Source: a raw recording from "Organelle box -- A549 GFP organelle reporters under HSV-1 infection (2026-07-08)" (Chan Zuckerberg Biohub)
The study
Live A549 human lung adenocarcinoma cells, each well carrying one GFP-tagged organelle marker, are left uninfected or infected with mCherry-tagged herpes simplex virus 1 (HSV-1) at MOI 3 and imaged on a spinning-disk confocal.

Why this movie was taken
It is one of 32 infected fields (wells B3, C3) filmed with this marker, alongside 18 uninfected fields (A3, D3), in a collection pairing organelle reporters with label-free imaging. Nobody chose it for what it shows. Four panels of one field: top left, TOMM70-GFP (mitochondrial outer membrane), a maximum projection that may not span the cells' whole depth; top right, phase reconstructed from brightfield, one plane; bottom left, the virus's mCherry, which fills infected cells, one plane; bottom right, Hoechst (DNA), one plane. Seven frames, at 0, 3, 6, 9, 12, 15 and 18 h after virus was added; 0.351 µm per pixel. Cells can move, divide or detach unseen between frames. Fluorescence is shown with gamma 0.7 and fixed contrast; the brightest parts can saturate. Bleaching, drift and focus are not corrected. Fields of one well may overlap and are not independent replicates.

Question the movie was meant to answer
No specific question is stated; in general, do mitochondria, nuclei, cell shape and viral mCherry change over 18 h after HSV-1 is added, and if so when and in which cells?

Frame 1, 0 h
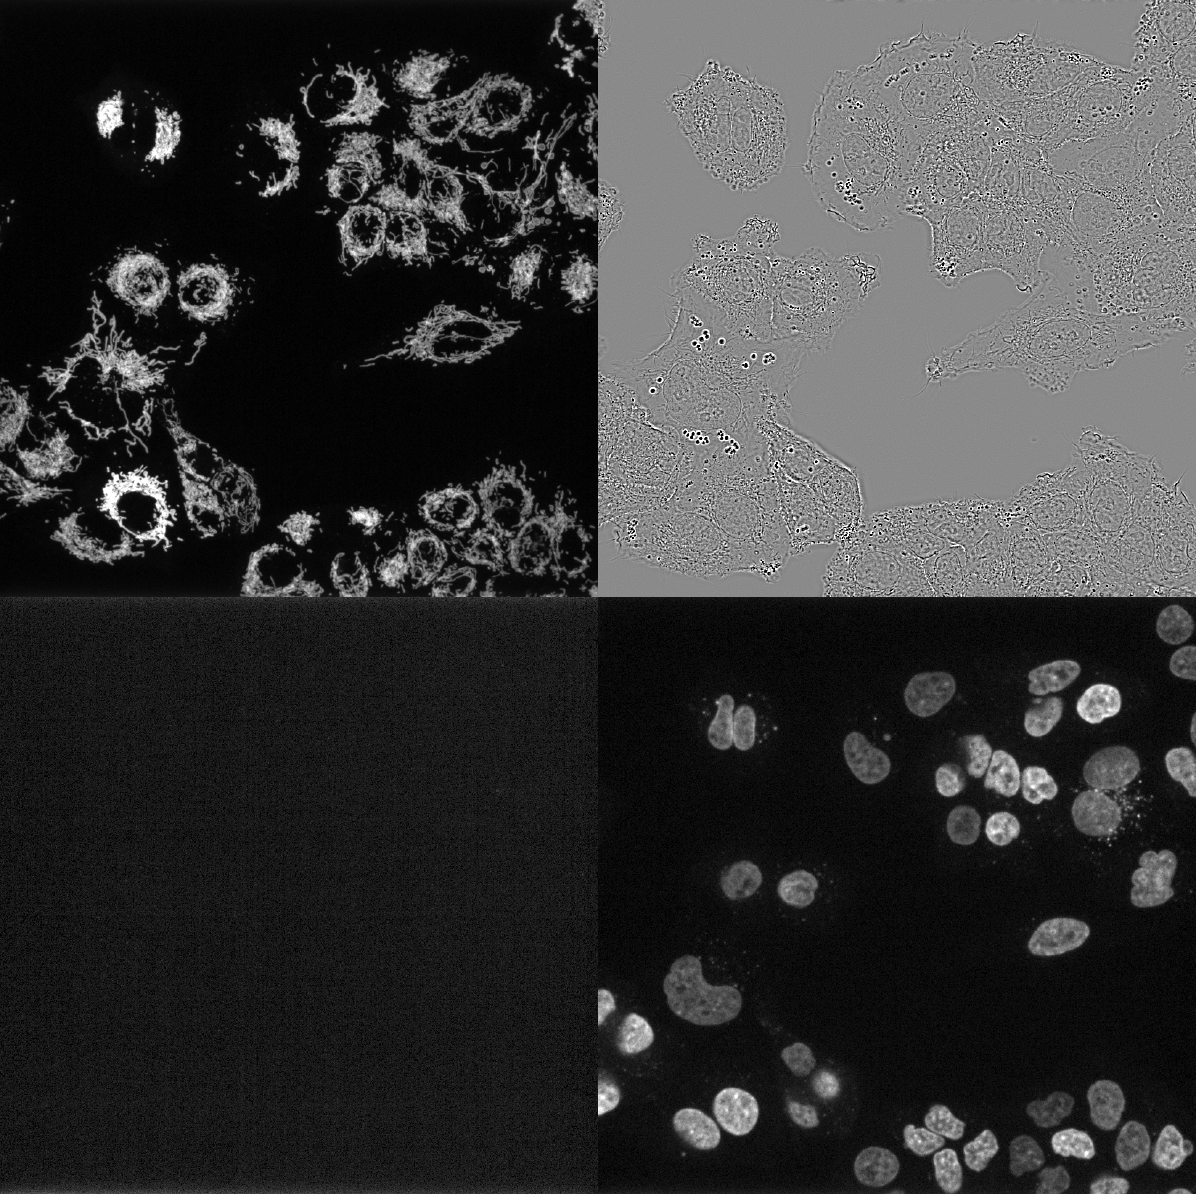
These A549 cells are flat, spread epithelial cells growing in islands with bare substrate between them, and at 0 h they still look like an uninfected culture. TOMM70, an import receptor on the mitochondrial outer membrane, outlines threadlike networks that mostly wrap the nucleus and in the larger cells extend toward the periphery. Such networks normally stay in balance through fusion, fission and transport along microtubules. A few ring-shaped mitochondria already lie at the edge of the large cell with paired nuclei in the upper island, so rings are not by themselves a sign of infection. One cell carries far more signal than its neighbours, probably because reporter expression varies. Around two closely apposed nuclei outside the islands, in one binucleate cell or two tightly joined cells, mitochondria sit in two masses on opposite sides, so uneven layouts exist before any viral effect.

Hoechst shows interphase nuclei with textured chromatin and dark, nucleolus-like gaps; some are lobed or kidney-shaped, and none is clearly in mitosis. The faint puncta around a few nuclei have no certain identity.

In other work, HSV-1 capsids travel to nuclear pores and release their DNA, then replication compartments push host chromatin aside and cells often round up. At a nominal MOI of 3, random entry would reach about 95% of cells. No cell shows mCherry above background, as expected before viral gene expression; this cannot tell us which cells virus has bound or entered.

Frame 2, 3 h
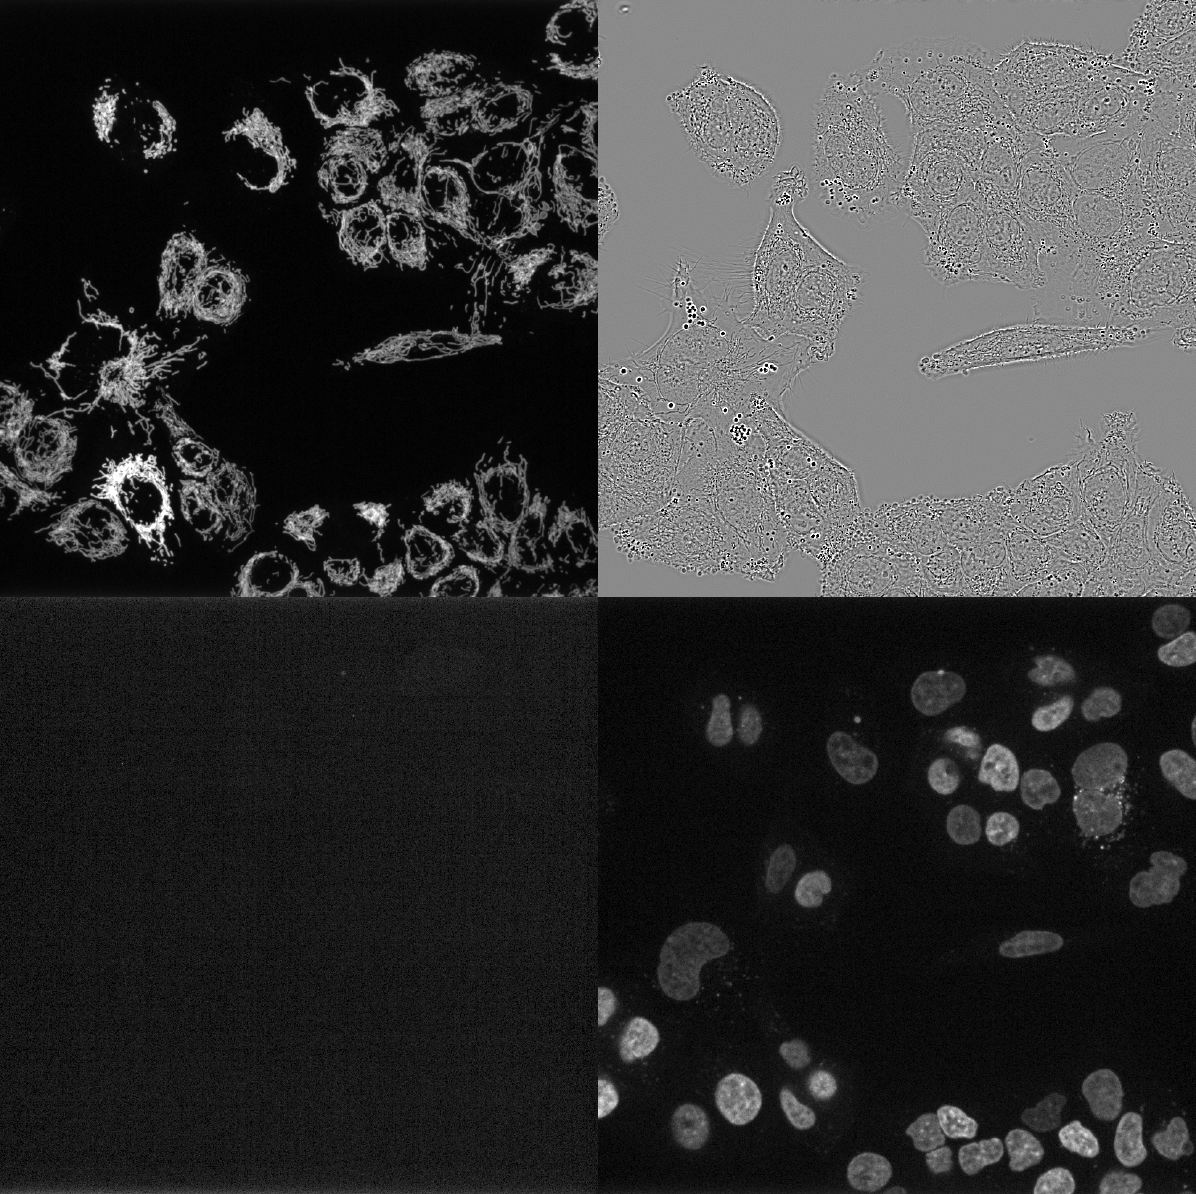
The cells are still behaving like a motile epithelial culture, with little sign that infection has altered them. Viral mCherry stays at background apart from very faint glows over two cells: one at the upper edge of the large island, over one nucleus only, and, fainter still, the flat cell just outside that island. These may be the earliest reporter expression, but they need the next frame to confirm them. Silence elsewhere does not mean those cells are uninfected, because mCherry has to be made and mature before it shows.

The isolated spindle cell has narrowed, its nucleus has slimmed, and its mitochondria now run along its long axis. Two neighbouring cells have drawn together. In the large cell with the kidney-shaped nucleus, the notch has turned and the mitochondrial mass still sits in it, radiating outward, probably along microtubules from a centrosome there.

TOMM70 still marks threads, more distinct in several cells, with no general fragmentation; flatter cells or focus could explain the sharper look. Nuclei keep their textured chromatin, and the weaker Hoechst in some may reflect focus or bleaching.

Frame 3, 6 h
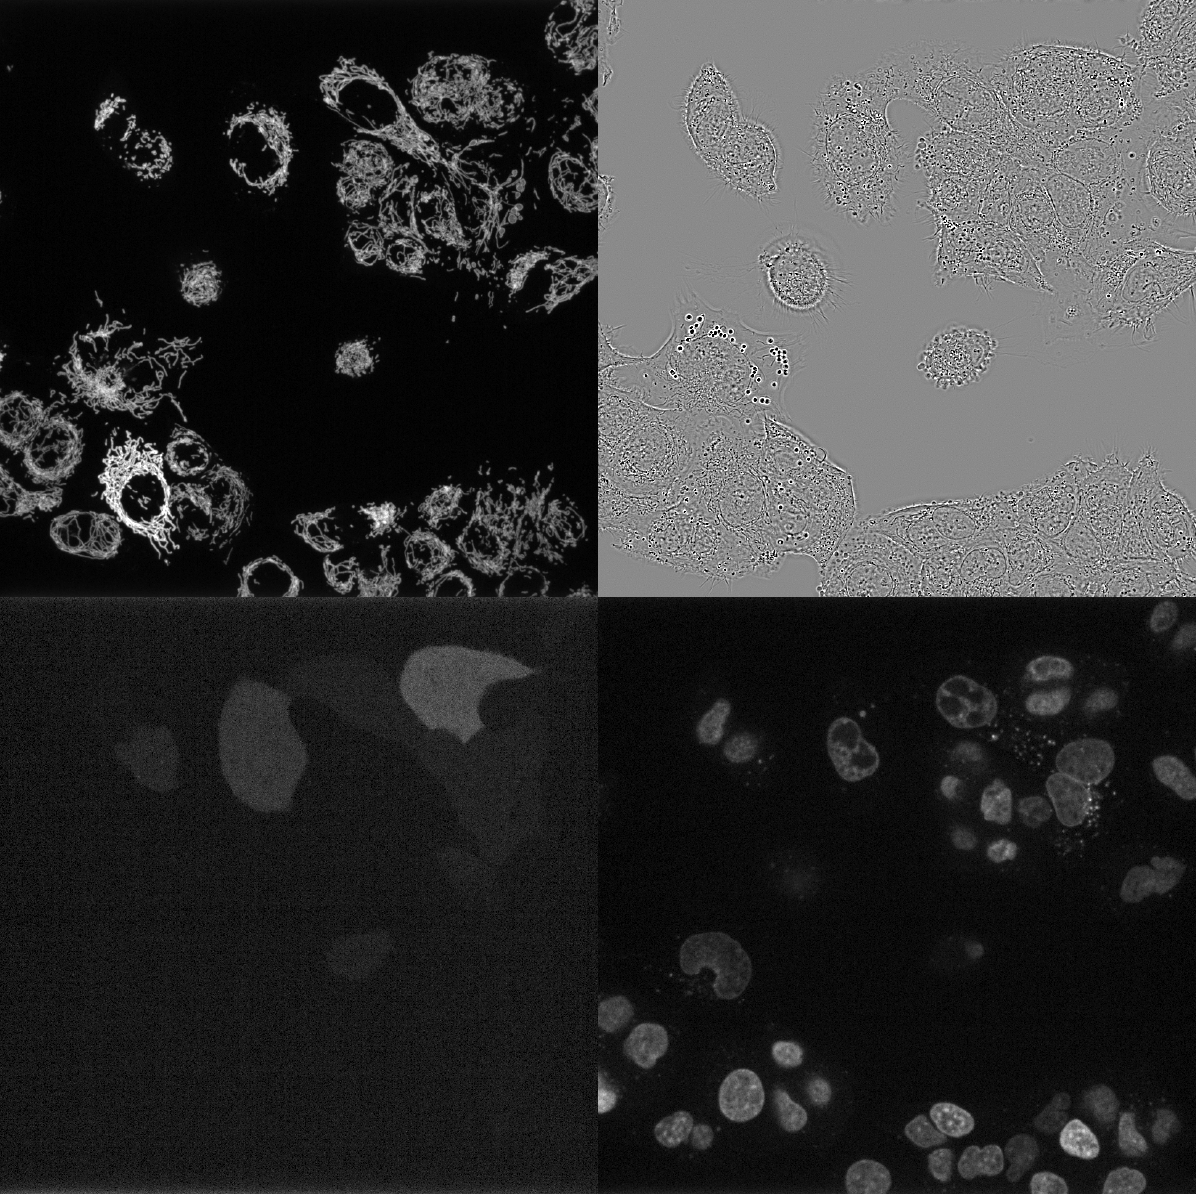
Viral gene expression is now under way in a subset of cells, and the earliest changes in nuclei and shape accompany it, possibly including the first cell fusion. The two cells with doubtful 3 h glows now carry the strongest mCherry, confirming early expression. Several others are weaker, while the lower islands remain silent, so cells are either out of step or unevenly infected.

The flat cell at the upper island's edge and the cell with paired nuclei carry one weak mCherry level, without a step over about 80 µm, and mitochondrial threads run between them; they may already share cytoplasm. The brightest territory, lit over a single nucleus at 3 h, now covers two adjacent nuclei inside one mitochondrial network, so it too may be a fused pair, or one cell spread over another.

In two mCherry-positive cells, the flat edge cell and the one just outside the island, nuclei have opened large Hoechst-poor areas with DNA pressed to the rim. These are probably viral replication compartments excluding host chromatin.

The spindle cell has rounded and gathered its mitochondria into a compact clump, with weak mCherry. Another cell rounded without detectable mCherry, so infection is not established there; its former neighbour is no longer identifiable. Most silent cells keep threads.

The two apposed nuclei outside the islands probably belong to two cells: the outline now has two lobes, with mCherry mainly in one, and the mitochondria are short fragments.

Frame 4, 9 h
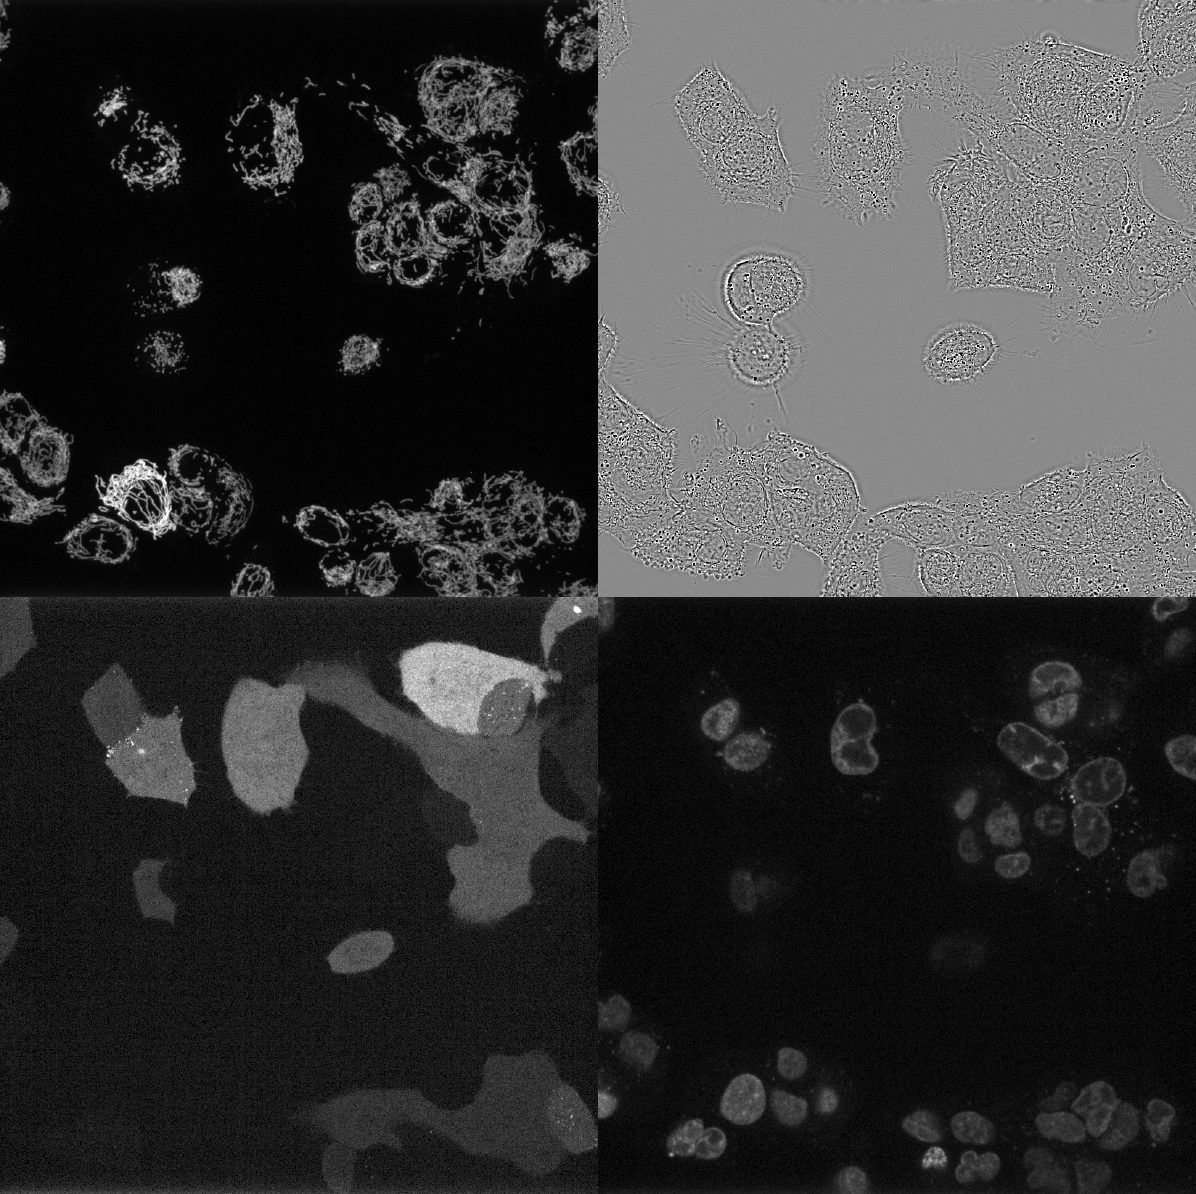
Viral gene expression is rising and spreading: mCherry brightens in cells already positive and appears in much of the lower-right island. The lower-left island is nearly silent, with a barely detectable glow over one dim-TOMM70 cell that holds two nuclei or lobes with rounded Hoechst-poor areas. Several more nuclei in the upper island show DNA at the rim around Hoechst-poor interiors, consistent with growing replication compartments.

The flat edge cell has lost the mitochondria around its old nuclear site, and a similarly marginated nucleus now lies beside the paired nuclei. The near-even mCherry level that joined these cells at 6 h has risen several-fold without a step appearing. A nucleus crossing into its neighbour's territory makes shared cytoplasm, perhaps through virus-driven fusion, more likely than chance similarity, though overlap could mimic this.

The two-lobed pair is two cells, as suspected: both have flattened and are positive at different levels, with mCherry puncta along their contact and one bright spot inside the stronger cell.

The upper rounded body, silent at 6 h, now has an mCherry crescent around a dark oval, so it probably contains two cells, of which one expresses the reporter. The spindle-derived cell stays compact as its mCherry rises. The spread cell with the kidney-shaped nucleus is no longer identifiable; a second rounded, mCherry-silent cell nearby may be it. Threadlike mitochondria persist in many positive and silent cells, so mCherry onset does not immediately fragment the network.

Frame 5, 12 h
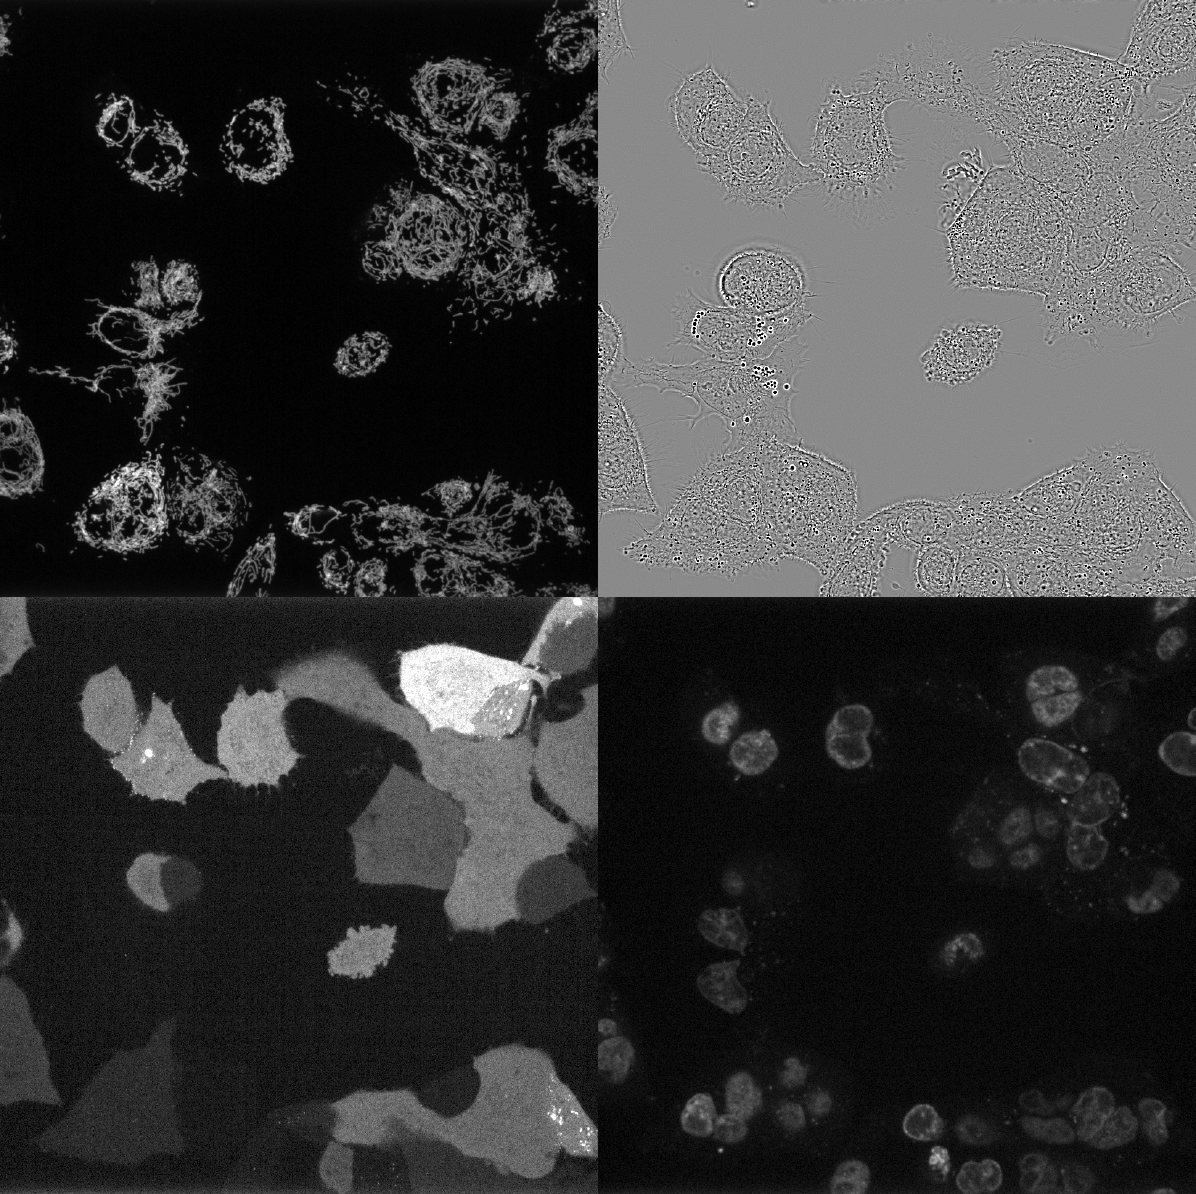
Infection is now remodelling groups of cells, probably by fusion. In the left part of the upper island, several nuclei that each had their own mitochondrial ring have gathered inside one shared network, and this formerly near-silent block now carries a nearly even level of mCherry. In the lower-left island, the very bright TOMM70 cell and the dim cell below it, faintly mCherry-positive at 9 h, have become one territory holding three nuclei. TOMM70 signal has risen around the dim cell's nuclei and fallen in the bright part, and mCherry is the same in both, although the bright cell was silent three hours ago. Mixing of mitochondria and cytoplasm after fusion explains this best. The dim cells on the other side have stayed out of it: their mitochondria keep a sharp border, and they are still mCherry-silent. HSV-1 glycoproteins can drive such fusion, and shared cytoplasm could carry mCherry into silent cells, but new infection may also contribute.

The pair and the flat cell beside it have drawn mitochondria in around their nuclei; the flat cell's spiked margin suggests retraction. The spindle-derived cell now has a knobbly edge and patchy Hoechst. In the upper rounded body, the oval has also become positive, still well below the crescent.

The lower rounded, mCherry-silent cell is replaced by two spread, silent cells with similar nuclei. Its rounding was therefore probably mitosis, not infection, though the division itself went unseen.

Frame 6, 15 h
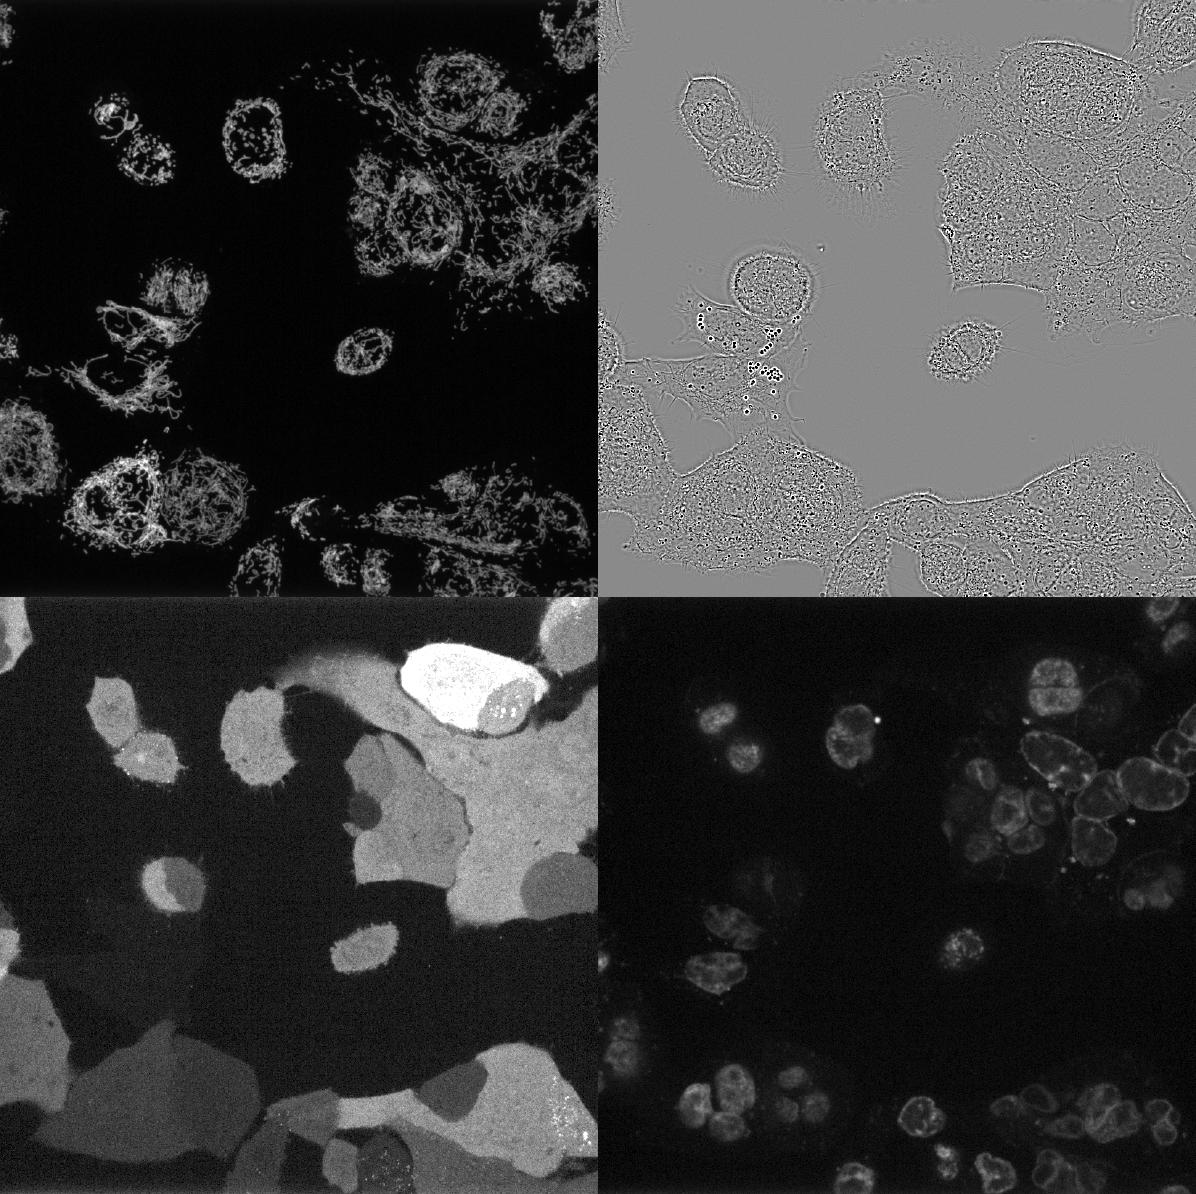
Infection is now joining more cytoplasm together while driving some separate cells to contract. In the upper island, the cell at the right margin has lost its boundary with the large mCherry-positive territory: the gap has closed, mCherry is within about 10% across both, and its nucleus has joined the row of enlarged, DNA-rimmed nuclei in a loose mitochondrial network. This strengthens the case for a syncytium. Fusion is selective, though: the brightest cell and several dimmer neighbours keep sharp mCherry steps, so their membranes probably remain sealed.

The left block, even at 12 h, now shows steps at its free edge: three small cells differ from it, one dimmer, one nearly silent, and the lower one about a fifth brighter. At least that lower cell had only matched the block by chance, so equal signal alone is weak evidence for fusion.

In the lower-left island, the territory formed from the bright and dim TOMM70 cells still abuts the dim mass beside it without mixing, three nuclei on each side. The dim mass has turned positive at a lower level, so it probably makes its own mCherry behind an intact membrane.

The upper-left pair has shrunk to little more than half its 12 h area, with smaller nuclei and compact mitochondria, consistent with cytopathic contraction. The spindle-derived cell's knobs have only partly subsided, but it has not broken up, arguing against progressive apoptotic blebbing. The two spread cells containing vacuole-like droplets are barely above mCherry background and retain threadlike mitochondria.

